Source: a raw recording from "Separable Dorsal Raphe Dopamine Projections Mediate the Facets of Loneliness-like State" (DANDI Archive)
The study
The authors image central amygdala neurons in freely moving DAT-Cre mice and ask how dorsal raphe dopamine input and social isolation affect the way these neurons represent social and non-social stimuli. Dopamine neurons express red-light-gated ChrimsonR or, as a control, tdTomato. Mice explore a three-chamber arena for 5 min, then for 10 min with an unfamiliar juvenile under one cup and a new object under another.

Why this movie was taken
It is one of many sessions (group-housed with or without red light, or after 24 h isolation), not chosen for what it shows. Male C398 (dominant rank, ChrimsonR) was isolated for 24 h; red light off. Neurons express GCaMP7f (brighter when active), seen by one-photon miniature microscope through a GRIN lens. Left: spatially filtered fluorescence. Right: each pixel minus its 25th percentile in this clip. The outer ring is the lens rim, which can flicker with motion; the filter leaves dark halos round active cells. The 59.7 s clip starts 7.5 min into a 16 min recording, by protocol with juvenile and object present; approach times are not given. Each of 200 frames averages 6 raw frames (about 0.3 s, taking 20 frames/s). Already motion-corrected; bleaching not corrected. Scale not recorded; the picture may be rotated or mirrored.

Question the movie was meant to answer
Which central amygdala neurons, if any, change in activity during this phase, when and where in the field?

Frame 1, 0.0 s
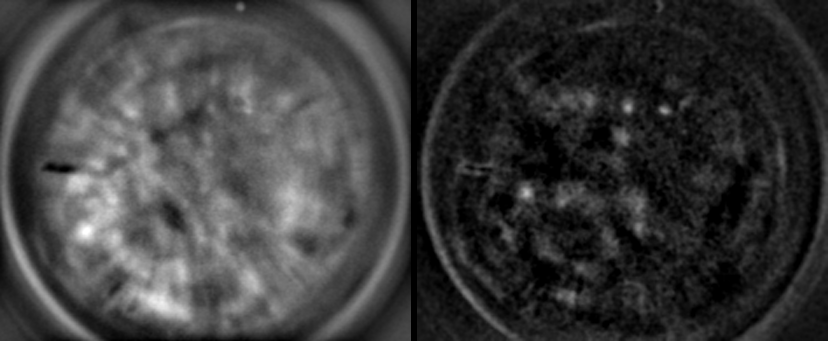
The central amygdala is a mostly GABAergic nucleus whose neurons inhibit one another and project to brainstem, hypothalamus and extended amygdala, shaping defensive, appetitive and arousal responses. Dorsal raphe dopamine neurons innervate it, and in other work they respond to social isolation. Here that input carries ChrimsonR but the red light is off, so any activity reflects the isolated mouse's own circuit while a juvenile and an object should be available. When a neuron fires a burst, calcium enters through voltage-gated channels and GCaMP7f brightens within a fraction of a second, then fades as calcium is cleared; single spikes may go unseen.

At this moment a sparse subset is above its own low level: two neighbouring soma-sized spots and a third, separate one in the close-up are the clearest candidate active neurons. Broader, dimmer patches between them probably mix out-of-focus cells and neuropil. Much of the remaining tissue sits near baseline, including areas bright in the filtered view, where standing fluorescence may reflect indicator expression or depth rather than firing. Paired edges along a dark, possibly vascular streak suggest slight residual tissue movement. One frame cannot tell whether these cells are rising or decaying, nor link them to the juvenile.

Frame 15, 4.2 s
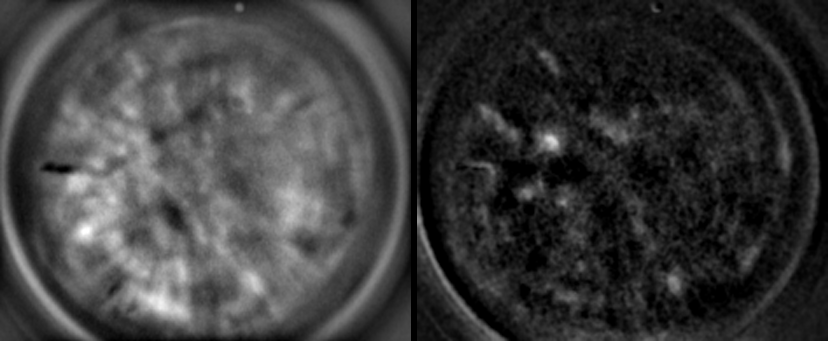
Activity passes from one small set of central amygdala neurons to another, while most of the tissue stays near its low level. The two neighbouring cells active at the start dim within about 2 s. The separate third instead brightens slightly further until about 1.8 s before weakening, so it was probably still firing during that time; its slow fade afterwards can be calcium clearance alone.

A neighbour of that third cell brightens around 2 s and then weakens. The strongest newcomer, a soma-sized spot nearer the dark vessel-like streak, is absent at 2.7 s, clear at 3.6 s and brighter now, as expected if calcium from successive spikes is summing. A distant cell also joins from about 2–3 s. Two elongated signals nearer the lens edge appear and persist; they may be somata stretched by off-axis lens aberration, or processes, with some contribution from movement.

Mutual inhibition could favour such turnover, but this sequence does not show it: the dark areas beside bright cells are expected filter halos. Nor can it be tied to the juvenile.

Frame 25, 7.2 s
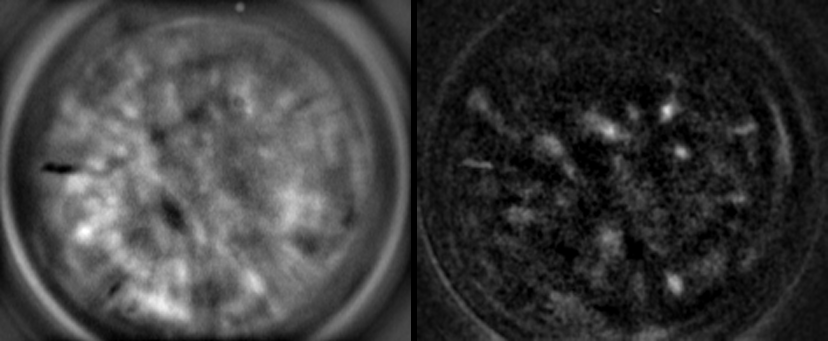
More central amygdala neurons are now active together, and they differ in time course. The former strongest cell, near the vessel-like streak, tapers over about 3 s, while activity spreads to the opposite half of the field. A compact neuron there is barely visible at 5.1 s, peaks by 5.7 s and fades steadily through 7.2 s. This fast rise and slower decay suggests a brief burst followed by calcium clearance. An elongated signal nearer the lens edge rises and falls with it, so shared input is possible, though 0.3 s bins cannot establish synchrony.

Other cells behave differently: one central cell flares around 4.8–5.1 s and fades, its neighbouring cluster strengthens and stays bright, and another climbs to its strongest at 7.2 s. The distant late joiner stays lit, probably through repeated firing. A broad, soft signal builds until about 6.6 s; it may be a deeper neuron or neuropil.

Recruitment overlapping the first cell's decline fits changing excitatory drive as well as mutual inhibition. No behavioural trigger is identifiable.

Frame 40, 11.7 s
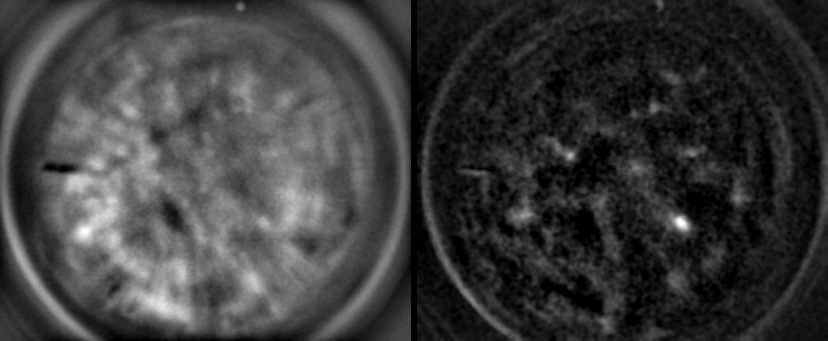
The co-active group dissolves, and activity passes to a new, smaller set of neurons. The upper cell that peaked at 7.2 s and the central cluster fade largely by 8.7–9.6 s, so their firing has probably dropped and calcium is being cleared. The lower compact cell fades more slowly, leaving only a weak signal.

Newcomers are staggered: a soma toward the side of the dark vessel-like streak is strong at 8.7–9.6 s, and an upper pair forms by 9.6 s; both then weaken. Twice, activity moves between adjacent cells. One small cell gives way to a neighbour that peaks around 9.6–10.2 s. Lower down, a cell active at 9.6 s is fading at 10.8 s as its neighbour emerges, and by 11.7 s that neighbour is the brightest in the field, probably after a burst.

Such near neighbours evidently do not fire as one unit; different inputs or local inhibition could separate them. The rim and broad tissue edges also shift at 11.7 s, so the faint streaks there may be motion, unlike the compact burst. No social trigger can be assigned.

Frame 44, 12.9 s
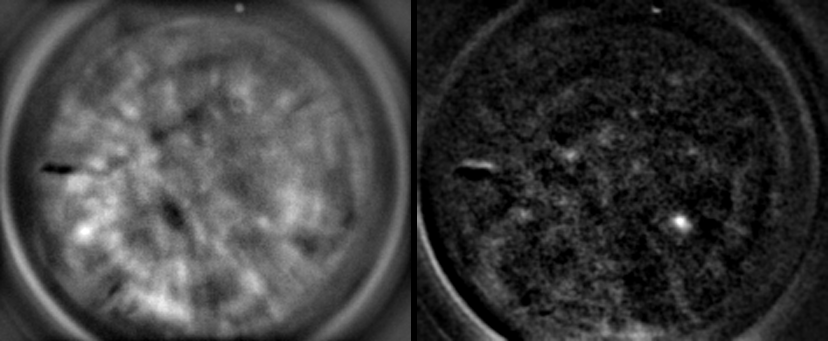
Central amygdala activity narrows to almost a single neuron: the cell that had just become the brightest in the field keeps nearly all of its signal through 12.9 s, while most others fall toward their low level. The earlier compact cell in this part of the field began fading within about 0.3 s of its peak, but this one holds for over a second with only slight dimming. That points to repeated spiking that keeps topping up calcium rather than the single burst suggested earlier, though slow clearance after a very large calcium load could contribute.

The weak upper cells disappear by about 12.6 s, and a soft patch on the opposite side shrinks and dims gradually, as expected when firing drops. A small cell near the centre declines more slowly and remains faintly visible.

The paired bright and dark edges on the dark streak strengthen abruptly at 12.0 s and stay, along with the rim, so the tissue has shifted slightly; this could exaggerate the faintest losses, but not create the compact, lasting signal. Whether this neuron is responding to the juvenile or the object, or to neither, remains unknown.

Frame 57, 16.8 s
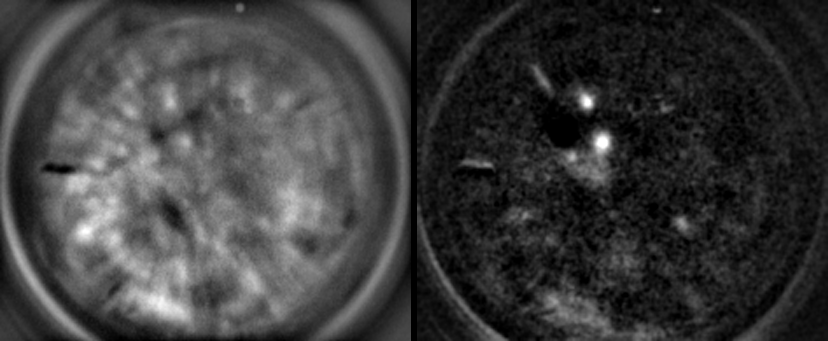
Activity shifts from the lone lower neuron to a central group whose members are recruited at different speeds. The lower neuron declines gradually over nearly 4 s and still keeps about half its peak signal, as expected if spiking tapers while calcium clears. Meanwhile, a central cell emerges by 13.5 s, is distinct by 15.0 s and climbs to about 16.8 s. A rise this slow suggests successive spikes adding calcium under sustained drive rather than one burst.

The soft patch beside it grows over the same seconds, possibly from neuropil, a deeper cell or scattered light, while the small adjacent cell changes little. In contrast, a second soma-sized spot is absent at 16.2 s and bright at 16.8 s, probably an abrupt burst. An elongated signal nearby, faint at 16.2 s, also strengthens; it could be a process or an aberrated soma.

A broad patch along the lower lens edge brightens too, from about 15 s. It lies over tissue with high standing fluorescence, so deeper cells or neuropil may be active there, but a small focus change is possible.

The deepening dark area between the upper signals is probably overlapping filter halos, so it is not evidence of inhibition. Shared input could explain the overlapping activity, but no social trigger is identifiable.

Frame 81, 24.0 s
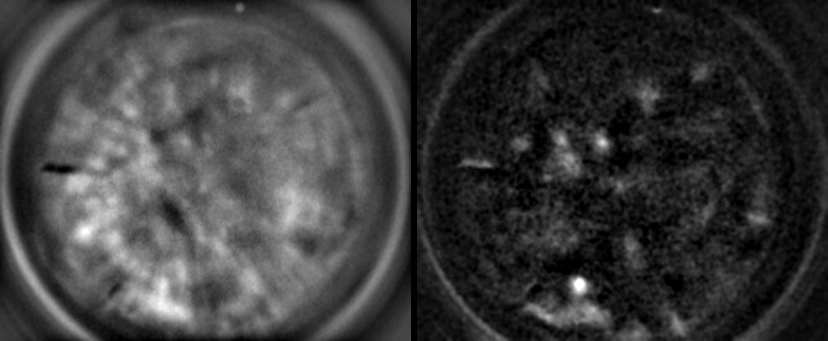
The central group breaks up neuron by neuron, and a cell near the lower lens edge becomes the strongest. The abruptly recruited upper cell holds until about 18.0 s, then falls to about a third of its peak by 21.6 s, as expected if firing stops and calcium clears. The elongated signal beside it stays strong through 19.2 s, after that cell has dimmed, so it is probably a separate source despite overlapping recruitment. The main central neuron keeps more than half of its signal at 24.0 s, about 7 s after its peak. The upper cell lost half in about 3 s, so the central one probably kept spiking at a waning rate.

The lower-edge neuron begins around 18 s, climbs until about 23 s and stays bright, probably under sustained drive. The broad patch beneath it also strengthens until about 21 s, so some background from deeper cells or neuropil may mix with it. An elongated patch above brightens earlier than the neuron peaks, then weakens. By 24.0 s small central cells and scattered peripheral spots join weakly. The dark area lightens as its bright neighbours fade, supporting a filter halo. Edge-like streaks in the lower tissue could reflect motion; no social trigger is identifiable.

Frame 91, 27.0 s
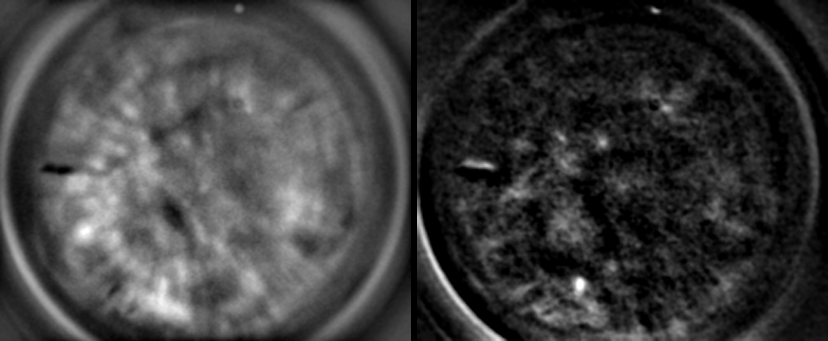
Most of the recently active central amygdala neurons wind down, while the lower-edge neuron outlasts them. The central cluster strengthens briefly at 24.6–24.9 s, then fades over about 2 s. Its small neighbours and the distant upper cell weaken too, suggesting that firing is tapering off and calcium is clearing. One small newcomer appears in the upper field: a compact spot, faint at 25.2 s, is clear by 25.8 s and strongest around 26.4–27.0 s, where a cell had peaked at 7.2 s, so that neuron has probably fired again. The lower-edge neuron has now been bright for over 5 s and stays strong to 26.4 s, so it probably keeps spiking. It looks narrower at 27.0 s, which could be an early decline or a shift in position.

A broad, soft patch above that neuron becomes more evident from about 25.5 s, perhaps from neuropil or deeper cells. But at 26.1 s the lens rim and both edges of the dark streak sharpen together, then intensify at 27.0 s. The tissue has therefore moved, and the new streaks nearby are probably displaced standing fluorescence, not recruited neurons. Movement may exaggerate the late losses, but the cluster was already fading by 25.5 s. The frames do not show whether the mouse was approaching or leaving the juvenile.

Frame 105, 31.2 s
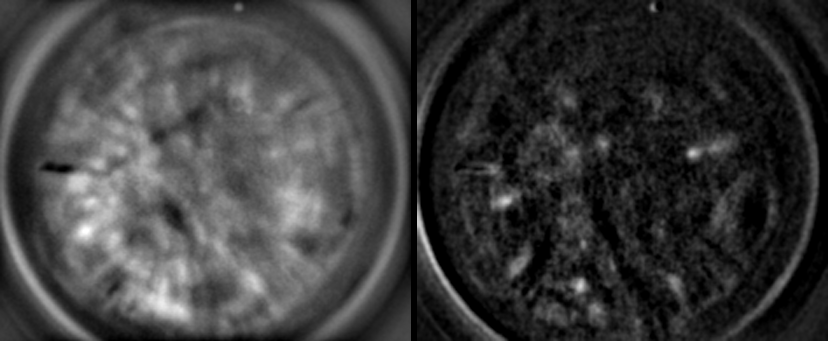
Central amygdala activity passes from the waning lower-edge neuron to cells on both sides of the field. That neuron dims gradually but still has over half of its peak signal at 31.2 s, about 13 s after it first appeared, so its firing is probably tapering rather than stopping. It regains its rounder shape at 27.6 s as the dark streak's edges weaken, so its narrowing at 27.0 s was mostly tissue shift. The main central neuron, active since about 13.5 s, briefly re-brightens at 27.6–27.9 s, probably with a new group of spikes, then resumes its slow decline.

On the far side, an elongated signal jumps up by 29.1 s, probably from a burst, and fades from about 30 s. A compact spot at its inner end strengthens at 30.6–31.2 s as the rest dims, suggesting a neighbouring neuron, although a soma and its process cannot be excluded. A lower cell on that side rises more slowly from about 28 s and holds; it sits where a cell was active at 3–9 s, so it is probably the same neuron firing again.

Near the dark streak, a cell faint at 30.6 s is bright by 31.2 s, with another elongated signal below it. Broad edges also shift at 31.2 s, so the latter especially needs confirmation. No social trigger is identifiable.

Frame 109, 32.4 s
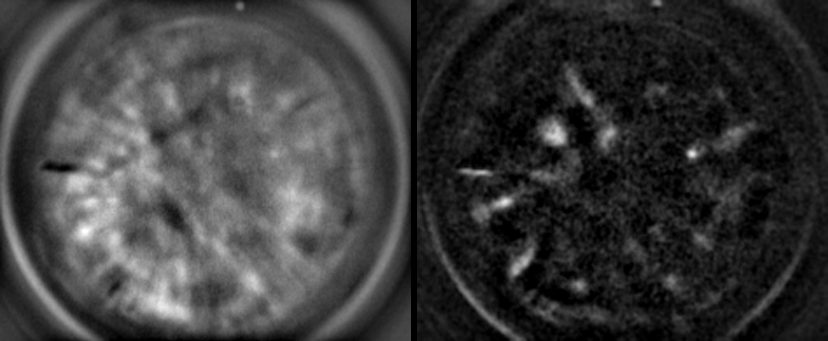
A new group of central amygdala neurons is recruited within about a second, in the upper part of the field. A patch that is only diffuse at 31.2 s resolves into a soma-sized signal by 31.8 s and stays bright through 32.4 s, as expected if a burst is followed by continued spiking. Two neighbours join: a central cell strengthens, and a compact spot jumps up at 31.8 s where the upper cell burst at 16.8 s, so one neuron has probably re-fired. By 32.1–32.4 s a streak extends outward from it, perhaps calcium in a process or a second, adjacent cell. Their overlap suggests shared excitatory drive, though it does not prove it.

Beside the cell near the dark streak, a dimmer neighbour appears at 31.8 s and builds. The elongated signal below persists as the rim settles, so neuronal activity is now likelier than motion alone. The sharp line on the dark streak is still probably displaced tissue. On the far side, the earlier elongated signal keeps fading, while a different one lights up beyond it at 32.4 s, near the outer source seen at 5.7 s; the inner spot holds throughout, favouring separate sources. Compact cells near the lower lens edge dim. No social trigger is identifiable.

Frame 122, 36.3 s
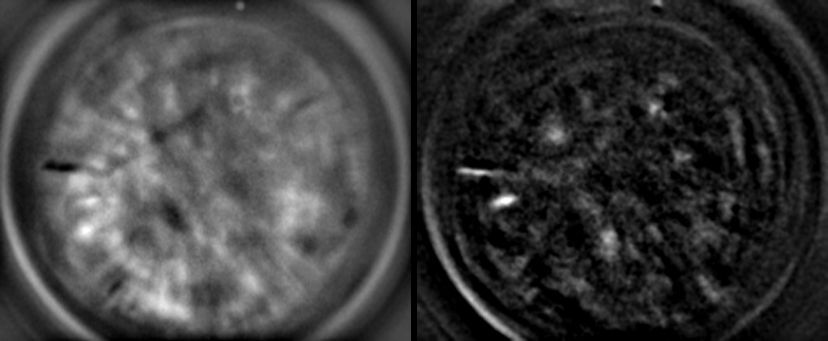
The upper central amygdala group disbands at different speeds while one neuron beside the dark streak keeps firing. That neuron strengthens until about 34.8 s, stays brightest in the field through 35.7 s and is only slightly weaker now, having been active for about 5 s, so spiking probably keeps replenishing its calcium. Its dimmer neighbour fades by about 34–35 s, so the two are not driven identically. The upper patch declines slowly and remains visible; its central companion and the streak largely disappear, as expected if drive wanes and calcium clears.

The elongated signal below fades gradually even while the dark streak's edges are quiet, further supporting neuronal activity over motion. On the far side, the outermost elongated signal drops by 33.0–33.6 s while the inner spot stays bright, strengthening the case for separate sources. At 34.2 s a second compact cell lights up abruptly right beside that spot, making a close pair. It sits where a cell burst at 5.7 s, so that neuron has probably fired again.

Other newcomers are modest: an upper far-side cluster builds from 33.6 s, and a lower central signal emerges around 35.1–35.7 s. The sharp rim arcs at 36.3 s indicate movement, so other faint textures there are unreliable.

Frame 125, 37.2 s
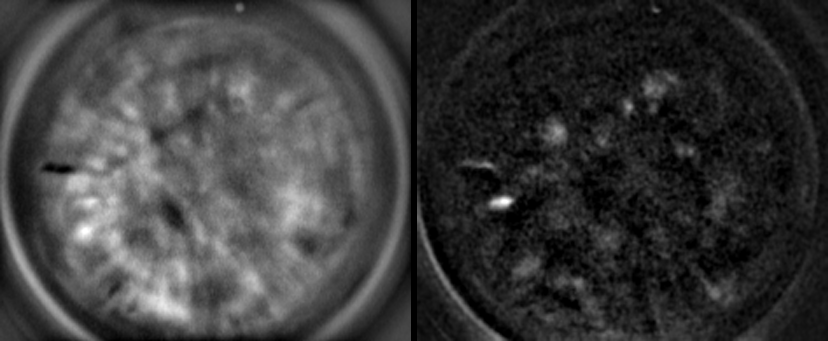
The central amygdala neuron beside the dark streak keeps firing while recruitment continues in the upper far-side cluster. That neuron has been active for about 6 s and dims only slightly as the tissue settles: the rim arcs fade and the streak's sharp edge weakens by 36.9–37.2 s. Its steadiness through this shift supports real calcium elevation, probably maintained by ongoing spikes.

The upper far-side cluster broadens from 36.9 s, and a compact spot at its inner side, indistinct during the movement, is clear by 37.2 s. This is probably a neighbouring neuron joining, perhaps through shared drive, although motion could have hidden an earlier start. The older upper patch holds its signal. Meanwhile, the lower central signal that emerged near 35 s weakens sharply as movement subsides, faster than the compact cells fade. Some of its peak was therefore probably displaced tissue, although a brief bout of firing may lie beneath it.

A soft patch toward the lower lens edge strengthens by 37.2 s and could be a deeper cell or neuropil. The small oblique spot near it at 36.6 s weakens as movement subsides, so it was probably displaced tissue. No social trigger is identifiable.

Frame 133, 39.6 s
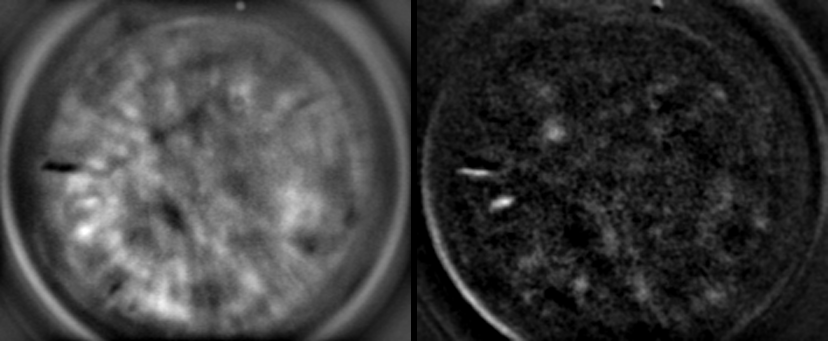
The central amygdala neuron beside the dark streak carries on as its recent partners drop out. It has now been active for over 8 s and is slowly dimming, yet it stays sharp whether the tissue is shifting or still. Its spiking is therefore probably tapering rather than stopping.

The soft patch toward the lower lens edge condenses into a soma-sized signal by 38.1 s, holds through 38.7 s and is weaker and diffuse by 39.6 s. That course favours a neuron, perhaps slightly out of focus, firing a brief bout, over the neuropil considered earlier. Its centre lies to one side of the elongated signal seen there at 31–35 s, so it is probably a different source.

The upper far-side cluster fades from 37.5 s, while its compact inner neighbour lasts until 38.7 s, so their overlap was not tight coupling. The older upper patch dims only a little.

By 39.3 s the rim and the streak's edge brighten together, so movement may exaggerate the last losses and makes most faint new spots near the lower edge unreliable. One of them, however, sits on the lower-edge neuron bright at 20–31 s, and that neuron may be firing again. No social trigger is identifiable.

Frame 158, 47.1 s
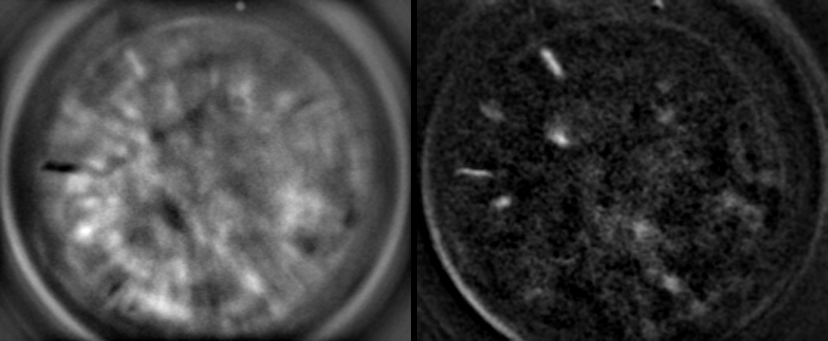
Central amygdala activity passes among close neighbours near the centre, then returns to the upper field. A compact cell appears by 40.2 s. An adjacent cell joins it by 42.0 s, dominates at 43.2 s, then fades through 45.9 s. The signal there at 47.1 s is slightly offset again, so it is probably a third neighbour, unlike a single neuron re-firing. A soft central patch builds and wanes over 40.8–44.7 s, possibly a deeper neuron or neuropil. The lower-edge neuron is clear again at 40–41 s and fades by about 43–44 s, a weaker second bout.

In the upper field, one cell strengthens from 43.2 to 44.7 s, then weakens. An elongated source near the lens edge is faint at 44.7 s and climbs to 47.1 s. It persists as the rim quiets after a movement at 45.9 s, favouring sustained firing in a process or aberrated soma, and matches one seen around 3 s. The older upper patch has nearly gone by 44.7 s; the sharper spot at 47.1 s sits slightly to one side, probably another neighbour.

The streak-side neuron keeps waning but still has about half its peak signal 16 s after onset, so its firing is probably sparse rather than silent. No social trigger is identifiable.

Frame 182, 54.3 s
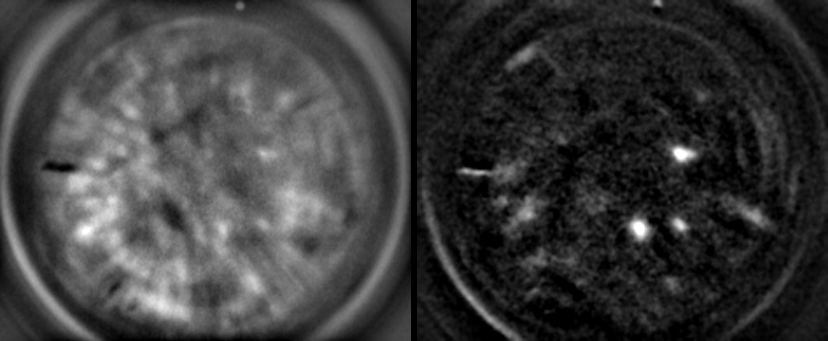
Strong activity concentrates in three central amygdala neurons recruited one after another. The first, near the centre, grows from a weak, diffuse signal at 47.1 s into a compact cell by 49.5 s. It peaks around 51.9 s and stays bright now, so repeated spiking is probably loading calcium faster than it is cleared, then holding it. A neighbour, barely visible at 51.9 s, is bright at 53.1 s and already dimmer at 54.3 s, as expected after a brief burst; it occupies the site of the lone lower neuron of 11.7–12.9 s. The third, farther up on the far side, is absent at 53.1 s and now rivals the first, standing out even in the filtered view. That points to strong, abrupt firing at the site of the bursts at 5.7 and 34.2 s. These look like the same neurons re-entering activity.

The lower compact cell active at 3–9 s also returns, peaking near 49.5 s and fading through 54 s. Meanwhile, the upper spot peaks near 48.3 s and fades over about 5 s. The upper elongated source also declines as another, differently oriented one builds beside it, probably a separate cell or process. The streak-side neuron finally becomes hard to separate from a soft adjacent signal; tissue movement blurs that handover. The staggered onsets argue against one simultaneous drive, but no social trigger is identifiable.

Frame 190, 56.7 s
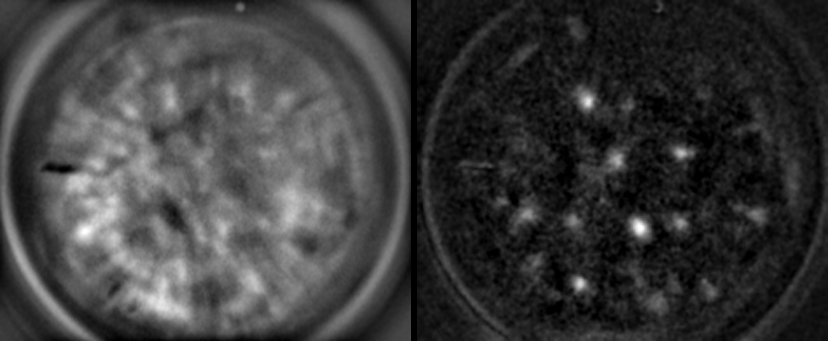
Central amygdala activity broadens from three neurons to a scattered set, as new cells join while all three earlier ones wind down. The upper far-side neuron fades steadily from 54.3 s, supporting an abrupt burst followed by calcium clearance. The first central neuron declines most slowly: more than 7 s after becoming a compact source it still has about 70% of its peak signal, so it probably keeps spiking at a falling rate. Its neighbour weakens, and the signal broadens abruptly at 55.8 s because an adjacent cell joins, at the place where one was active at 9.6 and 40.2 s.

Recruitment is staggered. The lower-edge neuron, bright at 20–31 s, returns by 55.2 s and strengthens through 56.7 s. An upper neuron, only diffuse at 55.8 s, is bright by 56.4 s and already slightly dimmer, suggesting a burst; it is at the site of the bursts at 16.8 and 31.8 s. A central cell appears with it and persists. Both appear after the dark streak's edge has faded, so movement is unlikely to have created them. Their near-coincident onset could reflect shared excitation, but no social trigger is identifiable.

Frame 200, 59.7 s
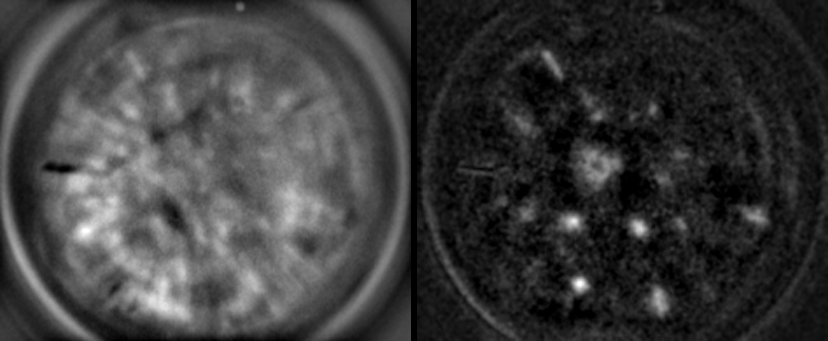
Central amygdala activity turns over again as the clip ends: the recent bursts decay while a broad central source and several compact neurons build. The upper neuron fades steadily over 3 s, supporting a burst followed by calcium clearance, and leaves a weak neighbour beside it. The upper far-side neuron also nearly disappears.

The recently recruited central cell decays as well, while a patch larger than nearby somata grows beside and over it from 57.3 to 58.2 s, then holds. The patch is probably a deeper, defocused neuron, or neuropil receiving shared input; its hollow centre at 59.7 s may come from defocus and filtering, not from a ring of cells.

A lower central cell, already faintly visible at 56.7 s, climbs steadily to the end, suggesting accumulating spikes, and a source near the lower edge strengthens gradually too. An elongated signal appears near the upper lens edge by 58.8 s and brightens even as the dark streak's edge quiets, favouring activity over motion; it repeats the one seen near 47 s. The long-active central neuron, bright for about 10 s, is down to a little over half of its peak, so its firing is probably tapering. No social trigger is identifiable.

